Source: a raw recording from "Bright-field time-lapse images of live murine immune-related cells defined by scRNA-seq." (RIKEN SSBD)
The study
The depositors filmed single live mouse cells, then isolated them with an automated cell picker and profiled them by single-cell RNA sequencing, which gave each cell its type. One set covers three cell lines (T cell, leukemia, hematopoietic progenitor), the other primary blood cells (CD4+ T, CD8+ T and B cells).

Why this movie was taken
It is one of many recordings in a collection pairing live-cell movies with a sequencing-based identity; it was not chosen for a particular event and may be uneventful. It shows one cell typed as the leukemia line, apparently imaged in a mixture of the three lines (inferred from the file name). Greyscale transmitted light, Nikon Ti2-E, 20x objective, one focal plane; brightness is optical contrast and depends on focus, with no fluorescent marker. 30 frames, 1 min apart, 0 to 29 min. The field is 32 x 32 µm, enlarged 4x (0.08 µm per pixel as shown), with fixed contrast and no frames dropped or averaged. The crop appears re-centred on the cell, so travel across the dish cannot be read. Any other cell in view is of unknown type. No treatment or control is recorded; medium, temperature and substrate are unknown.

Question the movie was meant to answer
No specific question is recorded; what can be seen of the cell's shape, outline and internal texture over 29 min, and do they change?

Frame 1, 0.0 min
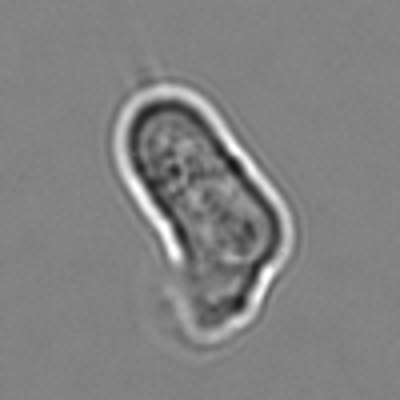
This is a single mouse leukemia-line cell, a blood-lineage cell that normally grows as a proliferating, loosely adherent or floating cell. Its shape is set by the actin-myosin cortex beneath the plasma membrane: even cortical tension rounds it up, whereas actin polymerisation at one end and myosin contraction elsewhere make it long and motile. The nucleus fills much of such a cell, with mitochondria and vesicles packed around it. Nothing is being perturbed; the recording asks how shape and internal texture vary before the cell's RNA is read.

The cell is already polarised, about 20 µm long and 9 µm wide rather than round. One end is a smooth, blunt dome with faint streaks beyond it, perhaps retraction fibres. The other narrows to an irregular lobe, where the strong edge contrast breaks on one flank and a faint veil spreads outside, probably a thin, flattened protrusion. This would fit a crawling cell led by the lobe, but one frame cannot show direction.

The body is granular, and a curved boundary near the lobe may be the nuclear edge, though without a stain this is a guess. A slight waist makes early cytokinesis worth considering, but no deep furrow is present. The continuous, refractile outline suggests an intact membrane.

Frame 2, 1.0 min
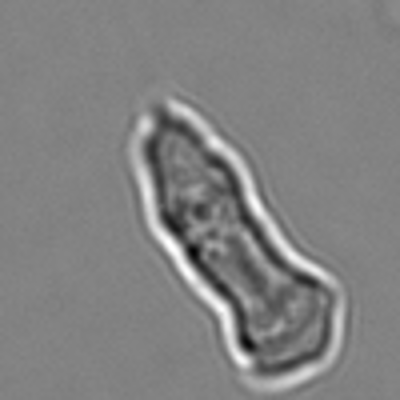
The cell is remodelling its cortex quickly. Within one minute it stretches from about 20 to 25 µm and its midbody narrows to roughly 7 µm. The irregular lobe has broadened into a blunt, fan-like end, while the smooth dome has drawn into a taper with a break in its outline at the tip. Against the fixed background the taper has moved outward by about 3 µm and the lobe end by 1-3 µm, but the body centre by less than 1 µm, so the cell stretches in place. Actin polymerisation is probably widening the lobe while myosin squeezes the flanks; neither end leads yet.

The faint veil beside the lobe is gone, perhaps withdrawn or absorbed into the broader end. Coarse granules cluster in the midbody and the tapering end looks smoother. A dark granule, probably the same one in both frames, has shifted by only about 1 µm, so the end has probably drawn out past the granules rather than pushing them along. A curved boundary persists near the broad end, but its nuclear identity stays uncertain. Cytokinesis now looks less likely, because the cell thins along its length without forming a localised furrow.

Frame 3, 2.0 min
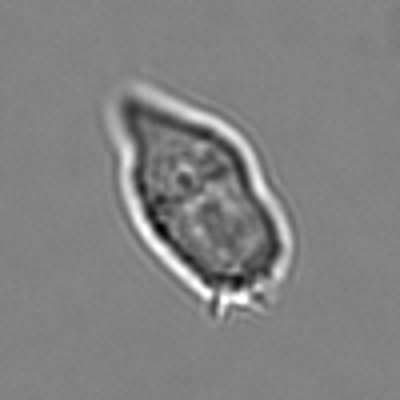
The cell pulls in its broad end and shifts bodily toward its tapered end. It shortens from about 25 to under 20 µm and widens from 7 to roughly 9-10 µm at the middle. Against the fixed background the broad end withdraws by about 9 µm, the tapered tip advances by about 4 µm and the body centre moves about 7 µm the same way. A dark granule, probably the same one in both frames, moves about 5 µm with the body. Short spikes now project from the withdrawing end, probably retraction fibres left as the membrane came away from adhesions, though actin-filled filopodia are possible. Myosin contraction is the likely driver, perhaps helped by elastic recoil toward a remaining attachment.

This overturns my earlier reading that the lobe leads: for now that end trails. The opposite end is pointed and soft-edged, perhaps thin or lifted out of focus, and lies on the side toward which the cell moves.

Coarse granules lie toward the point, beside a rounded, finer-textured region that is probably the nucleus, relaxing as the cell widens.

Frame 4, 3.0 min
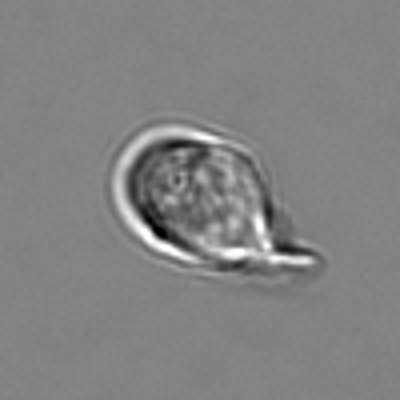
The cell keeps moving toward its former point and rounds up, while the spiky end behind it is drawn into a thin tail. The body centre shifts another 6 µm or so the same way, the pointed end is absorbed into a broad dome that advances about 3 µm, and the trailing side withdraws by about 7 µm. The body shortens from about 18 to 14 µm, still 9-10 µm wide, probably as myosin tension pulls the cortex inward. The point therefore lost its shape, but its side of the cell was the advancing one.

At the other end, the short spikes have given way to a narrow process about 4 µm long, with a faint web beside its base. It is probably a tether left as the body pulled back from an adhesion, or a uropod-like rear; a newly extended protrusion is also possible. Edge contrast reverses around the tail, suggesting that it and the dome sit at different heights, so some of the apparent shortening could be tilt.

A dark, ringed granule, perhaps the one seen earlier, now lies nearer the dome's edge. The finer-textured region is no longer distinct, through changed focus or rearranged contents, so the nucleus cannot be placed.

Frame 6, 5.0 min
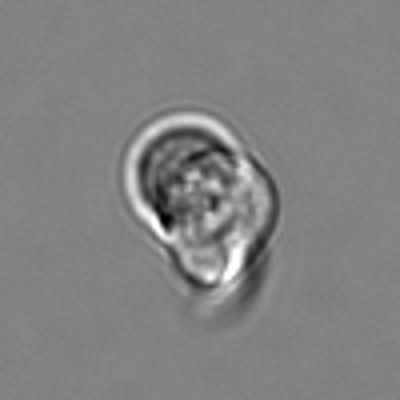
The cell stops travelling, does not finish rounding up, and starts protruding again from the side that carried the tail. The tail is gone within a minute, replaced by a faint, ragged veil reaching several µm beyond a sharp one-sided notch. By 5 min that veil has gone too, and the cell pushes out two smooth lobes with a weak veil beyond the narrower one. Such quick turnover suggests actin-driven sheets forming and folding back, though pressure-driven blebs could make the smooth lobes. My tether or uropod reading of the tail now looks less likely; it may have been a thin sheet seen edge-on.

The opposite dome stays rounded and holds its place on the dish to within about 1 µm, so it is probably where the cell is anchored, and the new protrusions do not yet move it. The dome's edge contrast is the reverse of the lobes', so the two probably sit at different heights, though which is higher cannot be told. Coarse granules stay mostly in the body, leaving the lobes clearer, as expected for new protrusions. The notch softens rather than deepening, which argues against a cleavage furrow.

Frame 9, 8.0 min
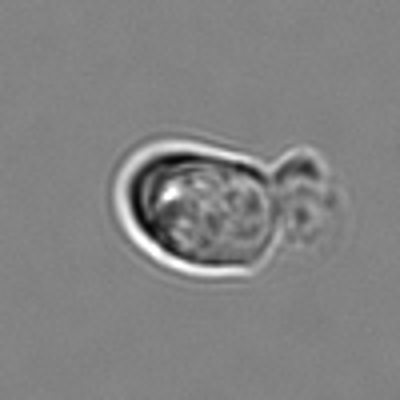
The cell keeps making and reshaping thin membrane on one side while its smooth dome persists on the other, so it now looks steadily polarised even though each protrusion is short-lived. The two lobes are gone by 6 min, replaced by a faint, ragged veil. At 7 min the body is nearly round, about 12 µm across, with a ribbon about 6 µm long whose line continues as a seam across the cell. A minute later the body is oval and a broad, scalloped veil projects 4-6 µm from one end.

This supports the view that the earlier tail was a sheet seen edge-on: these are probably actin-driven ruffles that fold, swing and flatten, although cell rotation could also turn them. Such ruffles can probe the surroundings or capture fluid, but no engulfed vesicle can be identified here.

The notch at the veil's base is not convincing cytokinesis, since the part beyond it is thin and faint, unlike a daughter cell.

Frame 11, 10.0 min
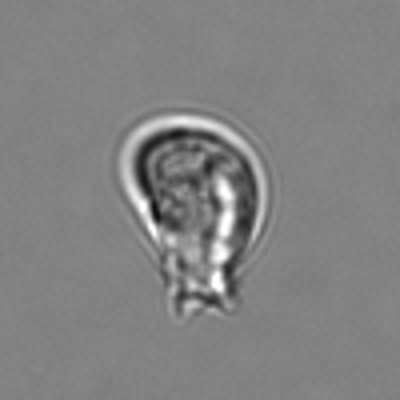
The cell keeps one domed and one ruffling end, but the axis joining them swings by about a quarter turn in two minutes. At 9 min the scalloped veil has become a crescent-shaped sheet along one flank, curling round toward a ragged new edge. By 10 min the cell is pear-shaped, about 16 µm long and 12 µm wide, with a tapered end about 5 µm across carrying two short prongs. Actin assembly probably spread sideways along the membrane and swung the protruding side round, although rotation of the whole cell could look the same. The steady polarity I described is therefore steady in form, not in direction.

A strongly refracting ridge lies between body and sheet at 9 min; a similar ridge about 9 µm long then runs inside the outline into the taper. It is probably a fold where the sheet has lapped against the body. The prongs could be the corners of a ruffle or retraction fibres.

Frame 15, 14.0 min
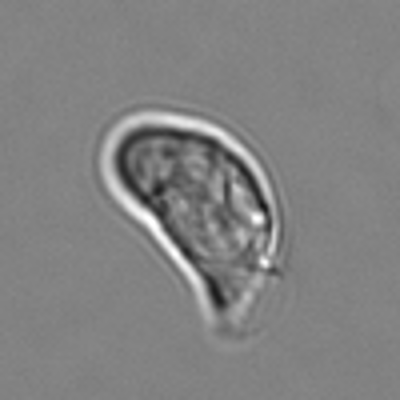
The cell keeps folding its membrane, then stretches into an elongated shape with a thin protrusion. By 11 min the pear-shaped taper has collapsed, leaving a thin sheet around the flank next to it. At 12 min the body is compact, about 14 by 12 µm, crossed by a straight ridge roughly 9 µm long that ends in a point outside the outline. The ridge has gone a minute later, which supports a ruffle folded over the surface rather than an internal structure. Two prongs joined by a faint web at 13 min likewise favour ruffle corners over retraction fibres.

By 14 min the cell is about 19 µm long and 10 µm wide, bent on one flank. The webbed side has become a tapered, nearly granule-free end, probably because its actin network is too thin or dense for organelles to enter. The granular body stops at a curved border, possibly the nucleus or packed organelles. The dome has kept not only its side but its place on the dish, within 1-2 µm since 3 min, so only the protruding region swung and returned. For these 11 min the cell has ruffled without travelling, perhaps because the ruffles gained too little grip to pull the body along.

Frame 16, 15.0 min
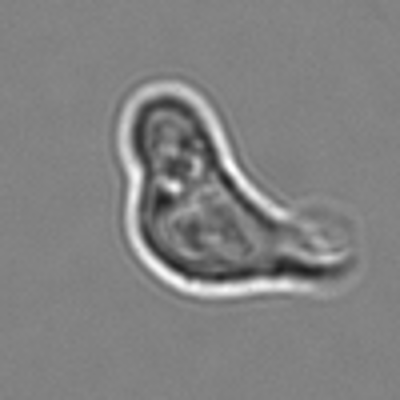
The cell breaks away from where it sat and turns sharply. Its body moves about 9 µm in one minute in the direction the thin end pointed at 14 min, with the dome following by 5-6 µm. It bends into an L as the clear, thin end swings roughly 60° toward the flank that was convex. Actin assembly has probably shifted to that side while the cortex tightened behind it, and the formerly bulging flank is now concave.

The domed end is now a narrower lobe, about 7 µm wide, with coarse granules packed at its neck. A rounded, finer-textured region about 7 µm across fills the bend and is a stronger nuclear candidate. Beyond it the protrusion, 6-7 µm long and largely free of granules, ends in a folded, faint sheet. A forward nucleus with lysosomes gathered in the uropod is known from other crawling leukocytes [PMC12307229, PMC8184920]. With the direction of travel, this order makes the dome a likely uropod-like rear and the thin sheet the front. The shallow one-sided indentation at the neck looks like contraction rather than a cleavage furrow.

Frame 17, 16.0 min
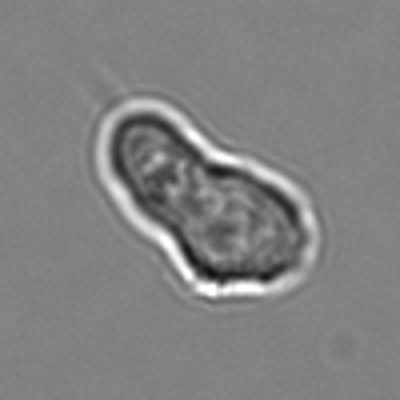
The cell flows into its new protrusion, straightening out of the L-shape as it moves. The body advances a further 9-10 µm, close to the direction of the thin protrusion. The dome comes forward about 9 µm and the front edge about 7 µm, so the midline shortens from about 26 to 20 µm because the rear catches up. The clear, folded sheet is replaced by a broad, blunt end about 11 µm wide, with a finely scalloped edge and textured contents reaching almost to it. Cytoplasm has probably filled the protrusion rather than the front being withdrawn. The scalloping suggests small ruffles or slack membrane.

Two faint, parallel streaks now trail several µm from the dome tip, back toward where the rear lay. They are probably retraction fibres, the thin membrane strands that migrating cells leave in their wake [PMC9786993], which strengthens the uropod-like rear reading. Coarse granules stay in the dome and neck, while the finer-textured region fills the front, though no complete nuclear border is visible.

The waist now indents both flanks, but remains about 7 µm wide, more consistent with contraction behind the nucleus than with cytokinesis.

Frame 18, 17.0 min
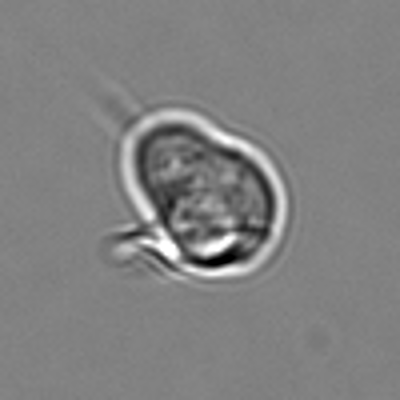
The cell draws its rear up behind a stalled front and contracts into a compact body, while its loose membrane gathers into a folded sheet. It shortens from about 20 to 15 µm, mostly because the dome moves forward about 4 µm while the front edge stays where it was. It widens through the former waist, as expected if rear cortical tension pushed cytoplasm back into the neck and front. The waist survives only as a shallow dent on one flank, which argues further against cytokinesis.

A wavy process about 5-6 µm long now leaves the flank near the front, and a strongly refracting crescent crosses that end beside it. The two are probably parts of one actin-supported ruffle, lapped over the body and seen partly edge-on, as around 10-12 min; the crescent could instead bound a fluid-filled pocket, but no closed vesicle is visible.

The streaks still leave the dome after it has moved, so they are attached to the cell. That fits retraction fibres being drawn out behind it, although their far ends are too faint to show whether they are fixed to the dish. The fold's contrast obscures any nuclear border.

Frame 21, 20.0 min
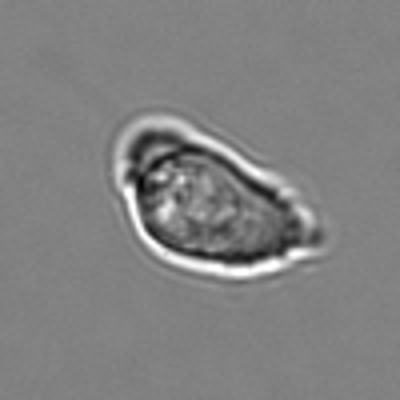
The cell unfolds its loose membrane into a new front, hesitates, then lurches forward about 10 µm in one minute. By 18 min the refractile crescent and wavy process are gone, the rear holds, and the cell is about 21 µm long, ending in a thin, scalloped sheet opposite the dome. So rapid a loss favours a surface ruffle over a fluid-filled pocket. At 19 min the sheet has become a taper with two short prongs and the cell has slipped back by about 2 µm. Between 19 and 20 min both ends advance together by about 10 µm and the cell turns roughly 30° into its direction of travel. It is then about 19 µm long, with a granule-poor tip swung to one side. Actin assembly has probably shifted along the front again, this time with enough grip to pull the body.

At the dome, a one-flank crease at 19 min appears as a curved boundary a minute later, leaving a small cap with coarse granules packed just inside it. The cell has probably folded its neck over a shrinking uropod-like rear as this was hauled forward; a bleb is possible, but its small, partly overlapped shape does not suggest a daughter cell. The streaks beyond the dome have nearly faded, through release or defocus.

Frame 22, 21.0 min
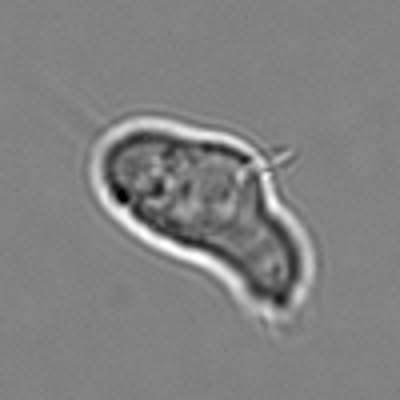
The cell travels on by about 7 µm and re-extends, opening its compressed rear and driving a new, thicker lobe forward at an angle to its former front. The front gains about 8 µm and the rear about 5-6 µm, so the cell lengthens from roughly 18 to 21 µm. The lobe, about 5 µm wide, bends toward one flank and ends in a small, ragged veil. Cytoplasm has probably filled this protrusion behind an actin-rich edge, since faint texture and a small granule now lie near its tip.

At the rear, the curved boundary has disappeared and the cap has merged into a smooth dome, leaving only a small dark spot on one flank. This supports a temporary fold in the neck over a bleb or daughter cell. The streaks beyond the dome are visible again, so their fading was probably defocus rather than the release I suggested.

A straight process about 2 µm long projects from the shoulder where the new lobe begins. It may be a ruffle remnant left as the front shifted, although a retraction fibre or filopodium is possible. Coarse granules remain mainly toward the dome, keeping the front-rear order.

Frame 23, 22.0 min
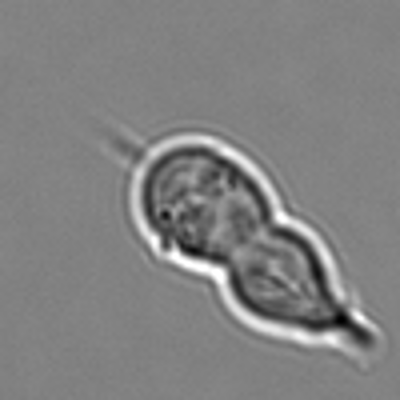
The cell pushes on about 9 µm, pumping its new protrusion into a second large lobe while a waist forms behind it, so a bent body becomes a nearly straight figure of eight. The front gains about 10 µm and the rear about 8 µm, and the cell lengthens from roughly 21 to 24 µm. The front lobe swells from about 5 to 8-9 µm wide, and the waist indents both flanks to about 6 µm. Cortical myosin has probably tightened here and pushed cytoplasm forward, although a stiff nucleus bulging on one side could also shape the constriction.

Cytokinesis deserves another look, but the cell was never seen to complete mitotic rounding, it is crawling, and a similar waist at 16 min opened within a minute.

The ragged veil is replaced by a narrow, dark process about 4 µm long, in line with a seam inside the front lobe; this is probably another folded ruffle. The shoulder process is gone, favouring a short-lived remnant. The extension beyond the dome is more distinct, and coarse granules remain mostly in the rear lobe, so polarity persists.

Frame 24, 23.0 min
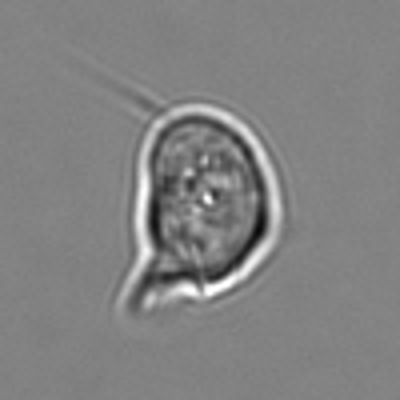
The cell hauls its rear lobe forward through the waist into one compact body, so the constriction was reversible and cytokinesis is again unlikely. Against the fixed background the rear advances about 10 µm while the front edge gains only about 1 µm. The cell shortens from roughly 23 to 15 µm, excluding its thin processes, and widens to about 11 µm. Tension in the rear cortex, with relaxation at the waist, would probably drive the cytoplasm forward this quickly.

The folded front swings round to a process about 4 µm long at one corner, with a faint sheet beside it; a fine line crossing the nearby edge is probably a leftover crease.

At the dome, the trailing extension now reaches about 10 µm rather than 5 µm and keeps nearly the same orientation while the body axis turns. It has lengthened as the rear moved away, which favours a retraction fibre held to the dish and drawn out behind the cell, although better focus could add apparent length.

Coarse granules now sit nearer the cell centre, so front-rear sorting has blurred.

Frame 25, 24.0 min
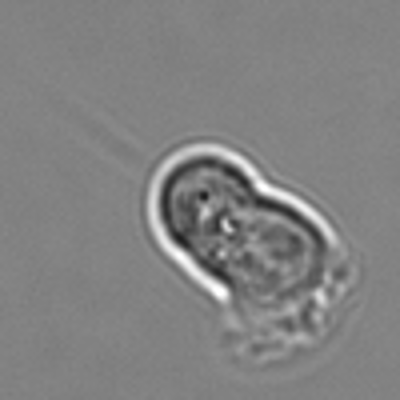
The cell unfurls its folded front into a broad, thin sheet and sorts its contents front to rear again, so the compact state at 23 min was only a pause. The narrow corner process is replaced by a mottled, scalloped veil roughly 11-12 µm wide, extending 3-5 µm beyond the thicker body. Actin assembly along much of that edge probably spread the membrane, with small ruffles giving the mottling. The front gains about 6 µm while the rear creeps only 1-2 µm, so the cell extends before it follows. The strong refractile outline stops where the sheet begins, as expected if the cell thins sharply there.

Behind the veil, a finely textured oval about 7 µm across has a fairly continuous curved border, the clearest nuclear candidate so far. Coarse granules lie in the neck and rear lobe, so their mixing was brief. A dent on one flank separates lobe from nucleus, more like a contractile neck than a cleavage furrow.

The trailing streaks are slightly fainter but keep nearly the same orientation, still fitting an adherent retraction fibre. The body now roughly aligns with them, with the veil on the leading side.

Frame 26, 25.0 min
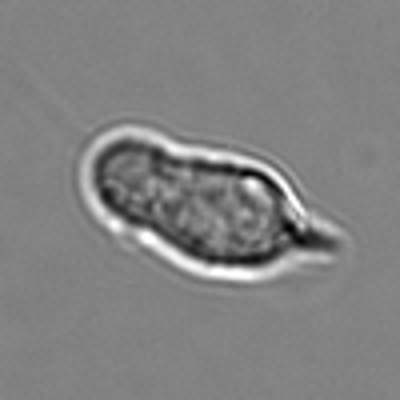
The cell moves forward into the space its broad veil covered, then forms a new, narrower front. The body shifts about 5 µm in the direction the veil faced, and the thick body edge now lies about where the veil's outer edge was. Cytoplasm has therefore probably filled the sheet as the cell advanced, rather than the sheet simply being withdrawn. A dark process about 4 µm long and 2-3 µm wide now leaves one end, with fine creases where it joins the body; it is probably a folded sheet seen edge-on, although a separate new protrusion is possible. A strongly refracting patch inside the adjoining shoulder could be a trapped fold or a vesicle.

Behind it, the thick body forms a smooth oval about 9 µm wide, while the rear lobe narrows from roughly 9 to 7 µm, as expected if rear cortical tension pushed cytoplasm forward. The neck dents remain shallow. Coarse granules and the nuclear border I favoured at 24 min are now indistinct, through mixing or a focus change.

The body axis has turned about 25°, but the trailing extension, now one faint thin line, has turned less and no longer aligns with it. That still suits a retraction fibre anchored outside the cell, perhaps thinning under stretch.

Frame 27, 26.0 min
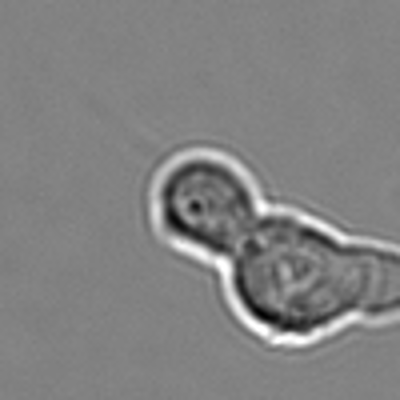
The cell moves on about 5 µm, pinching a tight ring between its rear lobe and main body while driving a thick lobe forward, giving it three sections. The rear advances about 4 µm and the front at least 6 µm. The neck narrows from about 7-8 to roughly 4-5 µm, the tightest so far, probably through cortical myosin contraction behind the nucleus that pushes cytoplasm forward. Folded membrane has given way to a smooth extension about 5-6 µm wide, with faint transverse arcs that may be creases or ruffles. Its tip leaves the field, so total length (at least 22 µm) and the leading edge are hidden; the continuous outline favours one cell, although contact with another beyond the crop cannot be excluded.

This is the strongest cytokinesis-like shape yet, but the unequal lobes, the forward travel and earlier reopened waists still favour reversible contraction. A dark, ringed granule is distinct in the rear lobe and another sits at the neck, while the front is clearer, so front-rear sorting is visible again. The faint trailing streaks still extend from the rear, back along the way the cell came, consistent with retraction fibres, though their anchorage cannot be tested directly.

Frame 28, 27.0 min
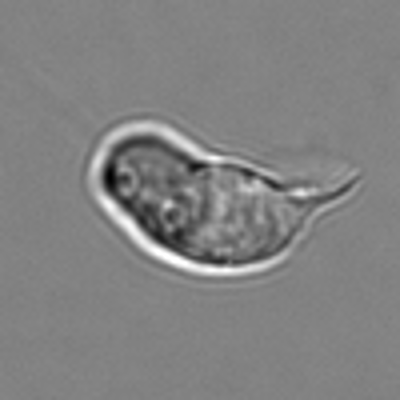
The cell relaxes its tight ring and withdraws the thick front lobe, so the three-part shape was another reversible contraction. The neck widens from about 4-5 to 7 µm, and only a shallow dent remains on one flank. This rejects the cytokinesis-like reading at 26 min and fits a local drop in myosin tension that let cytoplasm flow back between the lobes. The cell now lies wholly in the field, about 18 µm long without its process, and no second cell is joined to it.

The front has become a curved process about 4 µm long with a faint web along its concave side and a refractile spot at its base. It is probably the retracted lobe's slack membrane, gathered into a ruffle seen nearly edge-on.

Two ringed granules, probably the pair from 26 min, remain about 5 µm apart in the rear lobe and former neck, so front-rear sorting survived the reopening. The finer-textured front half could hold the nucleus, but its border is unclear. The trailing streaks are barely visible.

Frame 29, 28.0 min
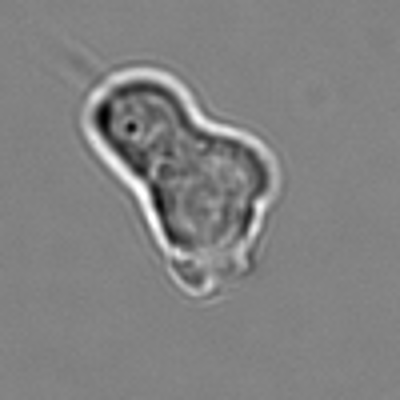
The cell turns its front by about 45° within a minute and unfolds the curved process into a broader, crumpled edge. Actin assembly has probably shifted along the front again, as in earlier turns. The new edge is about 7 µm wide and extends 3-4 µm beyond the thick body, with a faint middle between two folded corners, one looped into a pocket about 3 µm across. The pocket is more likely a ruffle curling over than a closed vesicle, because its border opens into the sheet, although a small bleb is possible.

Behind it, the body widens to about 10 µm around a rounded, finely textured region, a plausible nucleus with an incomplete border. The neck stays near 7 µm, so the cell is bending without renewed tight constriction.

The two ringed granules remain about 5 µm apart in the rear lobe and neck, indicating little mixing. The paired trailing streaks are clear again and keep their orientation as the body turns, so their faintness at 27 min was probably defocus, and an adherent retraction fibre still fits.

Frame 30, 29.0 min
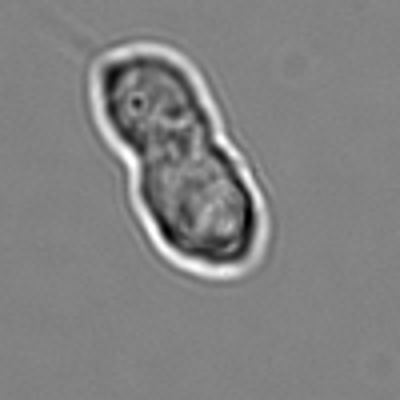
The cell ends the movie by filling its crumpled front into a smooth, rounded lobe and straightening into a two-lobed shape about 19 µm long. The body moves about 3 µm toward that front, and the new lobe reaches 2-4 µm beyond the old crumpled edge, so cytoplasm probably filled the slack membrane rather than the ruffle being pulled back. A small refractile crescent just inside the new edge may be its leftover fold, though a vesicle is possible. The front lobe narrows from about 10 to 8-9 µm. The neck stays near 7 µm but now indents both flanks, more like the earlier reversible waists than a cleavage furrow.

The ringed granule stays in the rear lobe, but the nearest similar dark body now lies about 3 µm away toward the other flank. It may not be the neck granule, so my claim of little mixing is less secure. No nuclear border is clear.

The streaks keep their orientation and meet a slightly angular corner of the rear, fitting an adherent fibre under tension. The cell stayed polarised with a continuous outline, repeatedly ruffling, folding and constricting without dividing. It sat still from 3 to 14 min, then crawled about 65 µm in 15 min with the ruffling end leading and the dome behind.

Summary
This leukemia-line cell behaves as a polarised, amoeboid cell whose cortex is remodelled every minute, first without travelling and then while crawling fast. Actin assembly probably pushes out thin sheets at one end, while myosin tension draws up the rear, narrows the neck and shifts cytoplasm between lobes; neither protein was imaged. Although the crop follows the cell, its position can be read against the fixed mottling of the background.

The cell stretched in place from about 20 to 25 µm by 1 min, then pulled back about 13 µm toward its tapered end and contracted to a 14 µm body by 3 min. From 3 to 14 min the dome stayed within 1-2 µm of one spot while ruffles extended, folded and withdrew beside it, including the scalloped veil at 8 min. It elongated at 14 min, broke away and bent into an L at 15 min, and had moved 18 µm or so by 16 min. After a pause at 16-19 min it advanced 4-10 µm a minute until 26 min, ruffling end first, forming waists at 22 and 26 min that reopened within a minute and spreading a broad sheet at 24 min that the body then moved into. It slowed after 26 min and ended two-lobed, about 19 µm long, roughly 65 µm from its resting place.

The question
The movie clearly shows that shape and outline change. The cell alternates between elongated (0, 1, 29 min), compact (3, 12, 17, 23 min), bent (15 min) and constricted (22, 26 min) forms, and its edge changes from smooth to ruffled (8, 24 min). It covers less area while it sits still (about 115-150 µm², halo included) than when stretched at the start (about 185-205 µm²). The outline gives no sign of rupture or completed division.

Internal texture is answered only partly. Coarse granules often lie toward the dome and a finer region toward the front, most clearly at 15 and 24 min, but this sorting blurs at 23 and 25 min. One focal plane and no stain leave the nucleus unconfirmed and granules hard to track. Travel is an estimate: a nearby speck stays within about 1 µm over 16-19 min, but slow drift of the dish cannot be excluded at other times. Any link to RNA identity cannot be judged.

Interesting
1. The cell ruffles both when it sits still and when it crawls about 4 µm a minute on average, so protrusion alone does not move it. Several steps follow the direction in which the thin front had just pointed (14-15, 15-16, 20-21, 24-25 min). This could mean an excitable actin front that moves the body only once it grips. I am fairly confident of the pattern, but not of the mechanism. Faster imaging of F-actin with adhesion-contact imaging, and Arp2/3 or integrin inhibition, would test it.

2. Deep waists resemble cytokinesis but reopen (22 to 23 min, 26 to 27 min). As the first opened, the rear advanced about 10 µm while the front stood nearly still, so the waist may be a myosin ring squeezing the rear contents forward past the nucleus. I am confident the deep ones reverse, but unsure of the cause. A DNA dye, a myosin reporter and acute myosin inhibition would separate contraction from nuclear bulging or abortive division.

3. Faint streaks trail from the dome at 16-29 min, lengthening from about 5 to 10 µm as the rear moved away at 23 min, and their lines mostly point back to within about 2 µm of ground the rear had crossed. They are probably retraction fibres held to the dish, implying a uropod-like rear. Confidence is moderate, because focus affects their visibility and their far ends are not seen. A membrane dye and uncropped imaging on adhesive and non-adhesive substrates would test this.

